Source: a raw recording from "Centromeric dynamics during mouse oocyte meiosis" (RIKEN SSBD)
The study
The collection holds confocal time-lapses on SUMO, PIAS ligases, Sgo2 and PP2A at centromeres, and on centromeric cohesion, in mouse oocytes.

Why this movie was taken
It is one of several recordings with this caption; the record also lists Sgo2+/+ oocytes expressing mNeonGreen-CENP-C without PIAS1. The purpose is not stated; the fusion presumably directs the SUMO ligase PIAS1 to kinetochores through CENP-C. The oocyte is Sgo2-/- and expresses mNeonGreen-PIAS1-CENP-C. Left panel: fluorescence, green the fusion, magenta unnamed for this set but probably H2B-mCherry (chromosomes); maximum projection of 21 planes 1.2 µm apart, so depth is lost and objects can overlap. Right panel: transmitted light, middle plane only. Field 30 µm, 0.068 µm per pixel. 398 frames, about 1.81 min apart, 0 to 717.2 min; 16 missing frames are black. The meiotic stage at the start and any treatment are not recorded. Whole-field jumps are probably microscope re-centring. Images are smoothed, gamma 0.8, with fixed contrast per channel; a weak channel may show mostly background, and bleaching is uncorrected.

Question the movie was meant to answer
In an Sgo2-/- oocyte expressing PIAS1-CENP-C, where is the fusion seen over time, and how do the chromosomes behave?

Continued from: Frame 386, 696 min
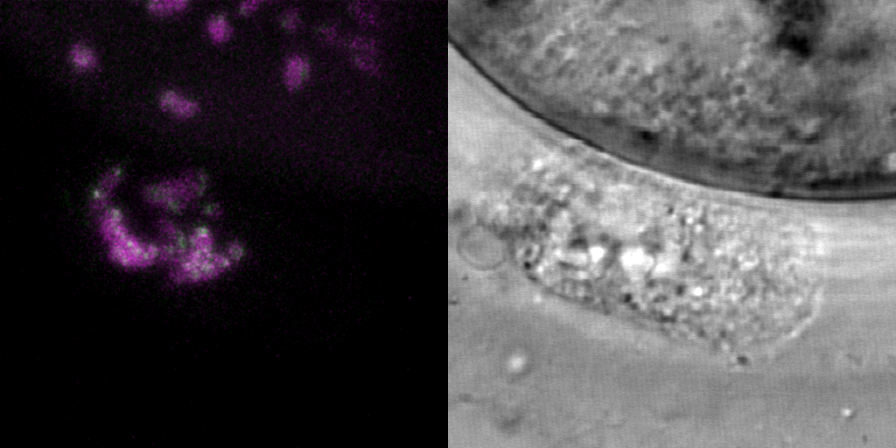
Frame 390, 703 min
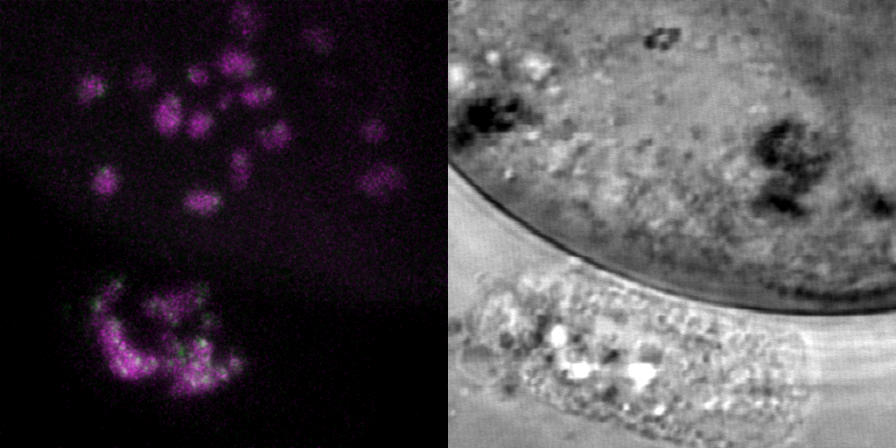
The oocyte's unaligned chromatids are still being moved individually, now in opposing directions. Against the polar body's unchanged masses, the chromatid nearest the cortex first drifts about 2.5 µm sideways and inward by 699 min, then reverses and moves about 3 µm the other way by 703. An elongated neighbour moves toward it, most clearly after 699, so if both are correctly matched, their gap closes from about 8 to 3.5 µm. Two bodies deeper in the group stay within roughly 1 µm from 699 min, and the organelle cluster shifts only 1-2 µm. Such convergence and reversal fit microtubule forces on unpaired chromatids better than the shared flow I inferred at 683 min, although strongly local flow remains possible.

One isolated body vanishes at 697 and returns at 699, probably a depth effect. The roughly 16 bodies at 703 mainly reflect a field jump. PIAS1-CENP-C remains as faint foci, some at chromatid ends, without anaphase II or decondensation.

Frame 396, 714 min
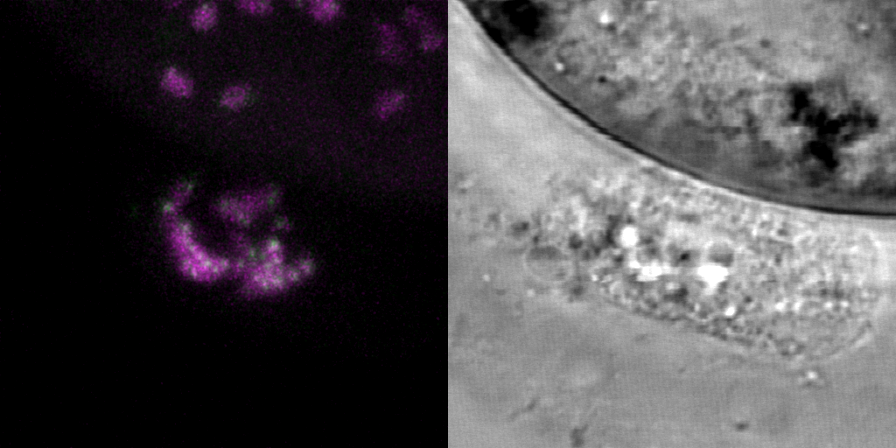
The oocyte's chromatids are still being moved separately without aligning. Against the polar body's unchanged masses, the chromatid on the near-cortical flank returns to within about 1 µm of its 703 min place at 706, 710 and 714, with apparent excursions of 1.5-2.5 µm at 705 and 712. Its neighbour fades in and out; if it is the same body at 714, their gap narrows from about 6.5 to 4 µm. An inner body scarcely moves from 706 to 710.

Meanwhile the organelle cluster moves roughly 4 µm toward and along the cortex, and a chromatid nearby approaches the cortex by about 1.5 µm from 712 to 714. Local flow probably contributes there, but the flank chromatid's stable average position argues against the whole oocyte turning. Microtubule tethering could hold that chromatid, although none is seen.

Both flank bodies are missing or barely detectable at 708, when the focal plane shifts, so this is probably a depth effect. The few bodies at 714 reflect a field jump of about 9 µm. PIAS1-CENP-C remains faint, and no anaphase II or decondensation appears.

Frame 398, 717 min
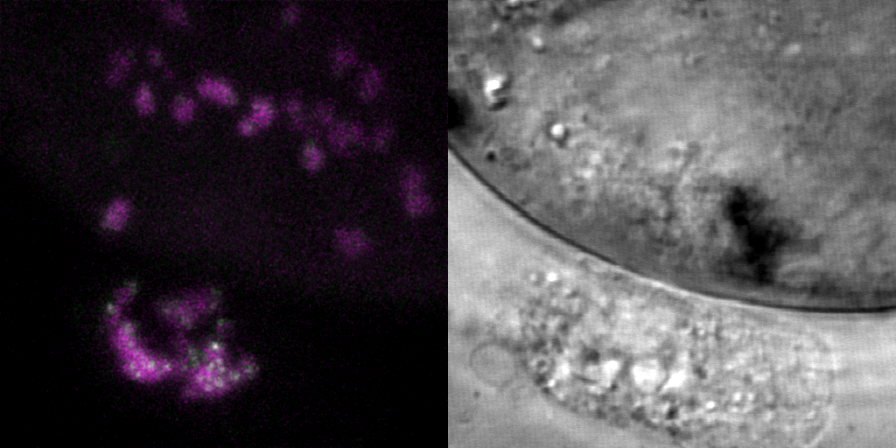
The oocyte's unaligned chromatids keep moving separately to the end of the recording. Against the polar body's unchanged masses, the flank chromatid moves nearly 2 µm toward the cortex by 715 min, then stops about 2 µm from it by 717. Another outer chromatid, if correctly matched, travels about 2.5 µm the same way, mostly by 715. Several inner bodies stay within roughly 1 µm, and the organelle cluster shifts less than about 1 µm, so turning or bulk flow explains these steps poorly. Microtubule forces remain likelier, although local actin-driven flow could carry chromatids near the cortex.

The flank chromatid's fading neighbour disappears again, probably a depth effect, and the extra bodies reflect a field jump of about 8 µm.

The fusion remains faint, with an occasional focus, on the oocyte's chromatids and clear on the polar body's masses. About 20 bodies end scattered, without a plate, anaphase II or decondensation: PIAS1-CENP-C evidently has not restored the sister pairing needed to align without Sgo2.

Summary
Meiosis I separates homologs, while Sgo2-PP2A normally protects the centromeric cohesin that holds sisters together until anaphase II. This Sgo2-/- oocyte began with about 20 condensed bodies, probably bivalents. They crowded together between 60 and 90 min while two diffuse fusion patches, probably forming poles, moved apart on either side. By 103 min they formed a plate with PIAS1-CENP-C foci toward both faces, as expected for homologs under tension. Anaphase I began at about 105 min, and two chromosome sets were about 20 µm apart by 112-116 min; one entered the polar body seen from 211 min. The oocyte's chromosomes clumped around 150 min and dispersed by 211 min without lasting decondensation.

About 27-30 small bodies at 208-211 min suggest that many sisters had separated, as expected without cohesin protection. These probable single chromatids kept moving unevenly until 717 min, with recurring rings and clusters but no stable plate or anaphase II. Microtubules probably moved them, with cytoplasmic flow contributing at times. The polar body probably died between about 255 and 380 min; its chromosomes then stayed compact and fixed.

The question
The movie answers this largely for localisation. PIAS1-CENP-C forms weak foci at 0 min, clear kinetochore-like foci by 90-103 min, spreads along arms from about 108 min, and returns to foci by 193-211 min. Later foci are faint in the oocyte and clear in the dead polar body (380-717 min).

Chromosome behaviour is clear in outline: homologs separate, then the oocyte's chromosomes stay condensed and unaligned (271, 452, 477, 676 and 717 min). Sister separation is inferred from body number and shape; it becomes visible as the clump disperses at about 195-211 min, though cohesion may have been lost earlier. A second oocyte of the same genotype and fusion also scatters small chromosomes after meiosis I; in a third, many later gather in a central group. An Sgo2+/+ oocyte with CENP-C alone forms a meiosis II plate. Without a matched Sgo2-/- control lacking PIAS1, the movie cannot show whether PIAS1 worsened, improved or did not affect alignment.

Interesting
1. The fusion spreads along chromosome arms from anaphase I, roughly doubling relative to chromosomes, then withdraws. CENP-C alone does the same in Sgo2+/+ oocytes, so PIAS1 is not needed; changing Cdk1 phosphorylation of CENP-C is a plausible cause. The spread is certain, the cause speculative. Compare a Cdk1-site CENP-C mutant, and manipulate Cdk1.

2. Diffuse fusion patches move apart to flank the chromosomes at 63-103 min, fade at anaphase and faintly reappear at 208-269 min. CENP-C alone also forms flanking patches, so PIAS1 does not explain them. They probably lie at spindle poles, with moderate confidence. Co-image pericentrin and microtubules.

3. The polar body loses its cytoplasmic fluorescence and smooth outline between about 255 and 380 min, yet its chromosomes keep compact masses and fusion foci for over five hours. It has probably died, so its stillness is a useful position reference but not a test of spindle activity. I am confident of the lost signal, and fairly confident of death. A membrane-impermeant dye would test it. Whether microtubules or flow move the oocyte's chromatids needs imaged microtubules, nocodazole, and separate actin disruption.

